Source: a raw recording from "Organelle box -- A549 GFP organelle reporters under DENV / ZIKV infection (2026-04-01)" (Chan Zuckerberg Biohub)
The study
Live human A549 lung adenocarcinoma cells, each well carrying one GFP-tagged organelle marker (SEC61B, TOMM20, EEA1 or CLTA), were imaged in 3D on a spinning-disk confocal, uninfected or infected with Dengue or Zika virus, with two replicate wells per condition.

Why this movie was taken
It is one of 17 uninfected CLTA fields collected for comparison with Dengue (18) and Zika (17) fields; it was not chosen for what it shows and may be uneventful. Left: GFP-CLTA, a marker for clathrin-coated vesicles, as a maximum projection that may not span the full cell depth (gamma 0.7; brightest parts can saturate). Right: label-free phase, one plane, reconstructed from brightfield. Scale 0.352 µm per pixel. Only 4 frames, at 0, 6, 12 and 18 h after the first frame, so cells can move, divide or detach unseen between them. In infected wells, filming began a few hours after virus addition; no dose is given. No channel reports infection, and the predicted nucleus and membrane channels are not shown. Bleaching, drift and focus are uncorrected. Fields of one well may overlap and are not independent replicates.

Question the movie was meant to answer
Without virus, what do the distribution and brightness of the CLTA signal, and the cells' shape, number and position, look like over 18 h, and does anything change?

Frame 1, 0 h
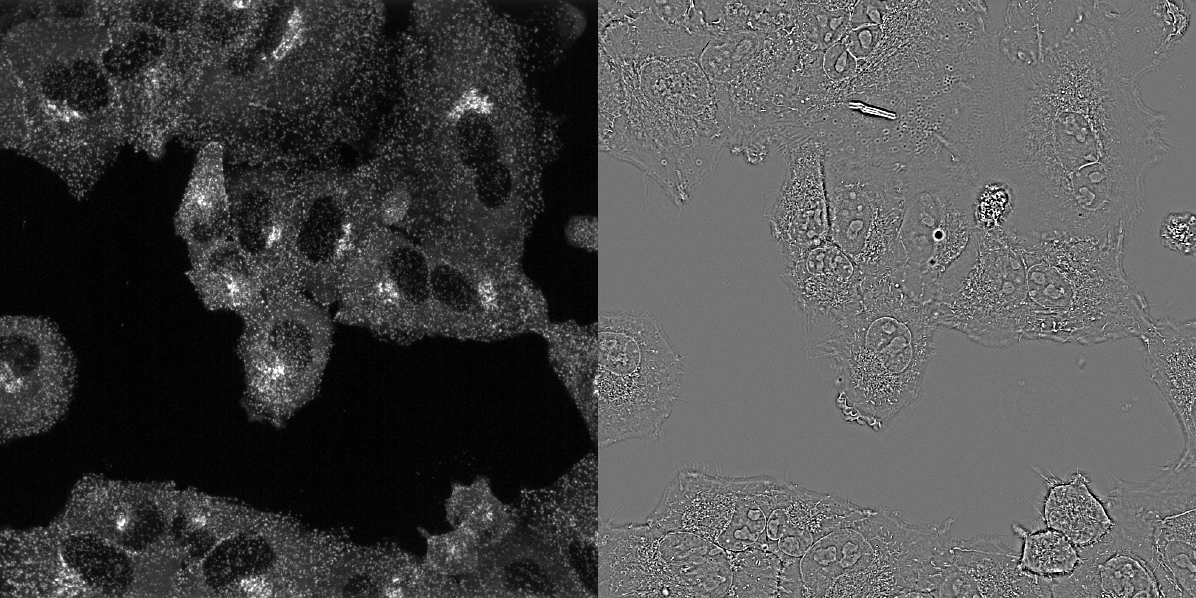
These A549 lung epithelial cells are running routine clathrin traffic. Clathrin light chain A binds the heavy chains of the triskelia that build coats at the plasma membrane, where they internalise receptors, and at the trans-Golgi network and endosomes, where they sort cargo. Coats usually assemble and shed within a minute or so, so frames 6 h apart can report only the steady-state distribution, not single vesicles. Dengue and Zika are known from other work to enter many cells by clathrin-mediated endocytosis; this virus-free field shows how much the system varies on its own.

At 0 h both pools are present. CLTA puncta dot the whole cell, including over the otherwise dark nuclei, where the projection probably adds coats on the membrane above or below. A dense cluster beside most nuclei fits the trans-Golgi and recycling endosomes, though no Golgi marker confirms it. The haze between puncta is probably unassembled clathrin plus unresolved coats.

The cells form flat, spread islands with nucleoli visible in phase, separated by open substrate they could migrate or divide into. Two neighbouring rounded cells near the lower island may be dividing or loosely attached; a few compact, granular bodies are probably dying cells or remnants, so some loss occurs without virus.

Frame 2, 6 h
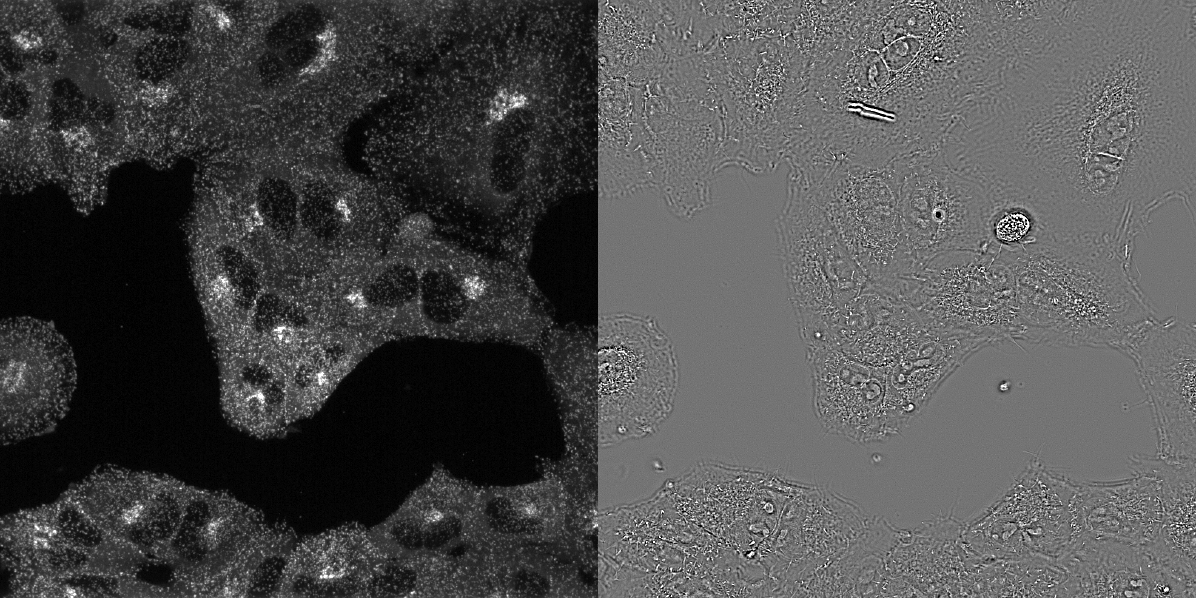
The islands are growing and spreading while clathrin traffic holds its layout; cells now cover about 66% of the field, up from about 59%. The single cell at the tip of the central island has probably divided: two cells now sit side by side there, each with its own CLTA cluster and small, lobed nuclei like those re-forming after mitosis. The rounded pair by the lower island has given way to flat, spread cells, favouring daughters re-adhering over dying cells, though the handover was unseen.

Cells along the central island's free edge have flattened and advanced, smoothing its outline, probably through lamellipodial spreading held together by cell junctions. The large cell beside it has spread outward, while a small bare pocket on their border has lengthened into a crescent gap, and a small opening has appeared inside the lower island, so contacts also break. One compact, granular body remains on the island with diffuse CLTA; the two near the field's edge are gone, probably detached.

Puncta and juxtanuclear clusters persist at similar brightness, including in the likely daughters, so the trans-Golgi-like pool has probably reassembled there after mitosis.

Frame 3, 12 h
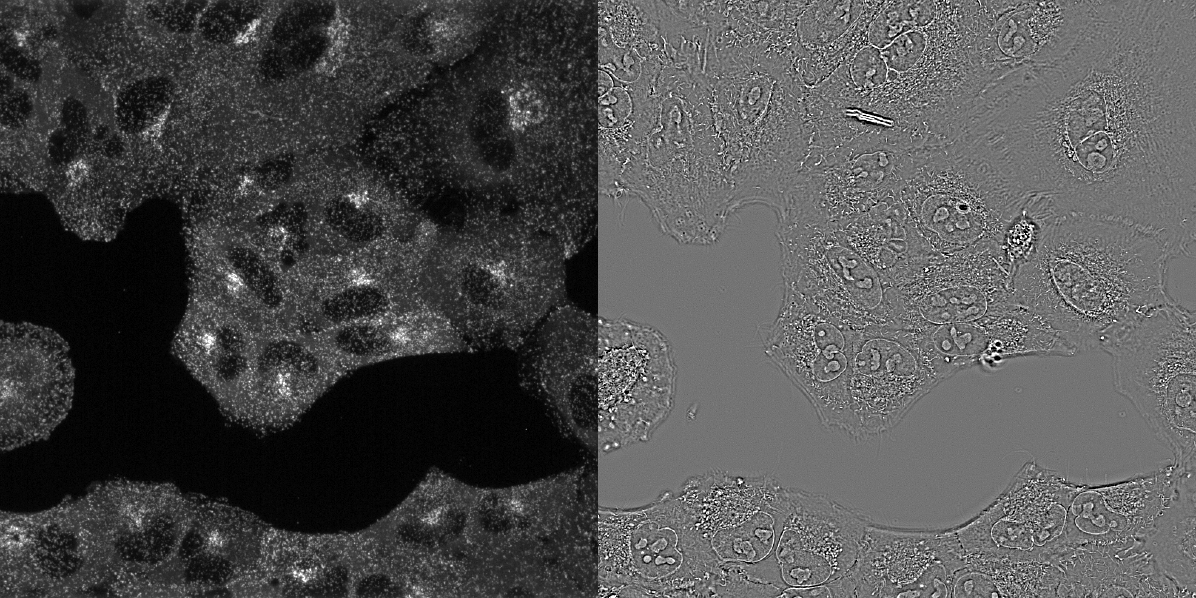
The central island is rearranging internally and broadening sideways, with cells exchanging places and remaking contacts while clathrin traffic keeps its layout. Its left flank has bulged outward, but the tip has gained no ground and may have slipped back about 3 µm. About nine nuclei now occupy the area that held eight, so a cell has probably divided or moved in unseen; six-hour gaps make individual identities uncertain. The right-hand cell appears to have separated from its partner and flattened into a broad fan, covering much of the open substrate beside it.

The crescent gap along the large neighbour has narrowed to a thin seam, but another small gap has opened on the same border beside the granular body, so these contacts probably break and re-form as cells crawl. The lower island has filled its small internal opening. Two cells at the tip, probably the earlier pair, have larger nuclei with clear nucleoli, one of them two-lobed or double, consistent with recent division followed by G1 growth.

Most traceable cells keep surface puncta and a juxtanuclear CLTA cluster, though the cluster's side of the nucleus varies, probably because the centrosome and Golgi reorient during movement. In the large cell it is dimmer and more broken up. The granular body persists, now elongated between neighbours.

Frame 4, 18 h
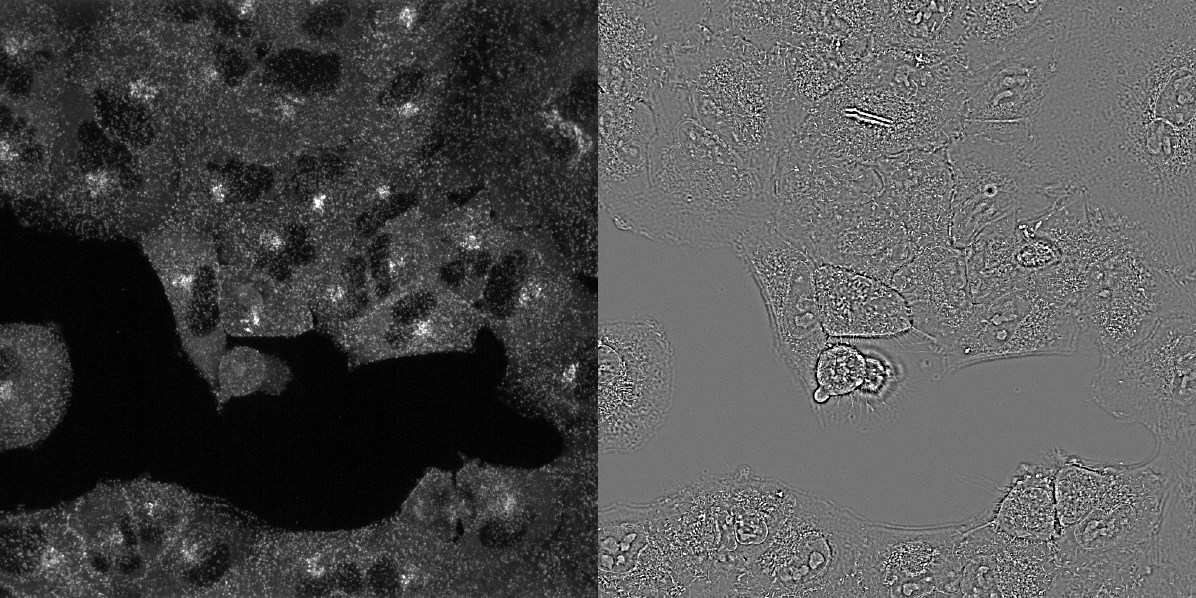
The central island is retracting at its tip, by about 30 µm where the gap is deepest, while edges elsewhere keep spreading: the notch where it meets the upper-left cells has filled. At the tip, one cell has rounded up, leaving fine fibres on the substrate, with a bleb and a dim, ruffled lobe beside it. Its CLTA is diffuse and finely speckled, without a juxtanuclear cluster. Mitosis could explain this, since the Golgi disperses then, but so could early death; no chromosomes are visible, nor the clear spindle pattern CLTA can form in mitosis (PMC2994903), to decide.

The neighbour above has contracted into a compact polygon with a straight, tense-looking edge, hazy CLTA over its nucleus and a tight cluster, probably because it is thicker. In the lower island, two neighbours have parted along a cleft, probably through actomyosin contraction outweighing adhesion; one has compacted and lost its dense cluster, the other keeps its own.

Behind the tip the island is more crowded, with about twelve cells, including two narrow parallel nuclei that may belong to daughters. The large neighbour's nuclear region has moved about 30 µm away from the island. Most other cells keep puncta and clusters, but the brightest clusters are about 15% dimmer than at 0 h.

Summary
These A549 cells run steady clathrin traffic: coats that usually form and shed within about a minute load cargo at the plasma membrane and sort it at the trans-Golgi and endosomes. CLTA shows the resulting steady state, surface puncta plus a cluster beside most nuclei.

At 0 h the cells formed flat islands around open substrate. By 6 h the central island had spread and smoothed its free edge, and its tip held two likely daughters, each with its own cluster. The rounded pair below had given way to flat cells. By 12 h neighbours had rearranged, the crescent gap beside the large upper-right cell had shrunk to a seam while another opened on the same border, and the central island had broadened without its tip advancing. By 18 h the upper-left notch had filled, but the central tip had retracted: one cell had rounded with diffuse CLTA, its neighbour had compacted, and two lower cells had parted along a cleft. Mitosis, early death or contraction could explain different parts of this. The central island held about seven, eight, nine and twelve cells in turn, through division, entry or both.

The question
The movie answers partly. Without virus, the two-pool CLTA layout persists in all four frames, and most cells stay flat and attached. Cell cover rises from about 59% to 66, 72 and 74% of the field. Brightness does drift: by 18 h the ten brightest clusters are about 15% dimmer and puncta stand out about 12% less, while the diffuse signal does not fall. Three other uninfected fields, from both wells, show similar losses of 12 to 18%, so a comparable drop in infected wells would not by itself indicate infection. Uniform bleaching alone fits poorly, because it should dim the haze too; focus, cell shape or a real shift from coats to soluble clathrin remain possible.

Shape, number and position change: spreading and probable division are clearest between 0 and 6 h, rearrangement at 12 h, and rounding, compaction, separation and crowding at 18 h. Cluster loss, rounding and local retraction are therefore not specific to infection. One field with six-hour gaps cannot give their rates or lineages, or show coat dynamics.

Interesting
1. The large upper-right cell shows two abutting nuclear compartments, each with nucleoli, in all four frames, but one CLTA cluster through 12 h, which by then is dimmer and more broken up. It is probably binucleate, with a Golgi perhaps loosened by spreading. Confidence: moderate for binucleate, low for the cause. DNA, membrane and trans-Golgi stains, with measured cell area, would test this.

2. The cell at the left edge keeps its outline and, once stage drift is removed, its position for 18 h, while island cells rearrange. Its interior does change: haze fills its nuclear shadow at 6 and 12 h, probably because its centre thickened, and the shadow returns at 18 h. Neighbour contacts may help polarise migration, or this cell may simply be slow. Confidence: high for the low displacement of its visible part, low for the cause, since the field edge cuts it and may hide contacts. Tracking many isolated and grouped cells, with E-cadherin perturbation, would help.

3. At 18 h rounding, compaction and retraction occur together at the central tip. A rounding or dying cell may have pulled on, or released, its neighbour. A cell in another field of the same well shows CLTA in opposed, spindle-like bands; the rounded cell here does not, which weakens metaphase but not other mitotic stages. Confidence: moderate for a link, low for its direction. Imaging every few minutes with DNA, caspase and myosin reporters would separate mitosis, apoptosis and contraction.

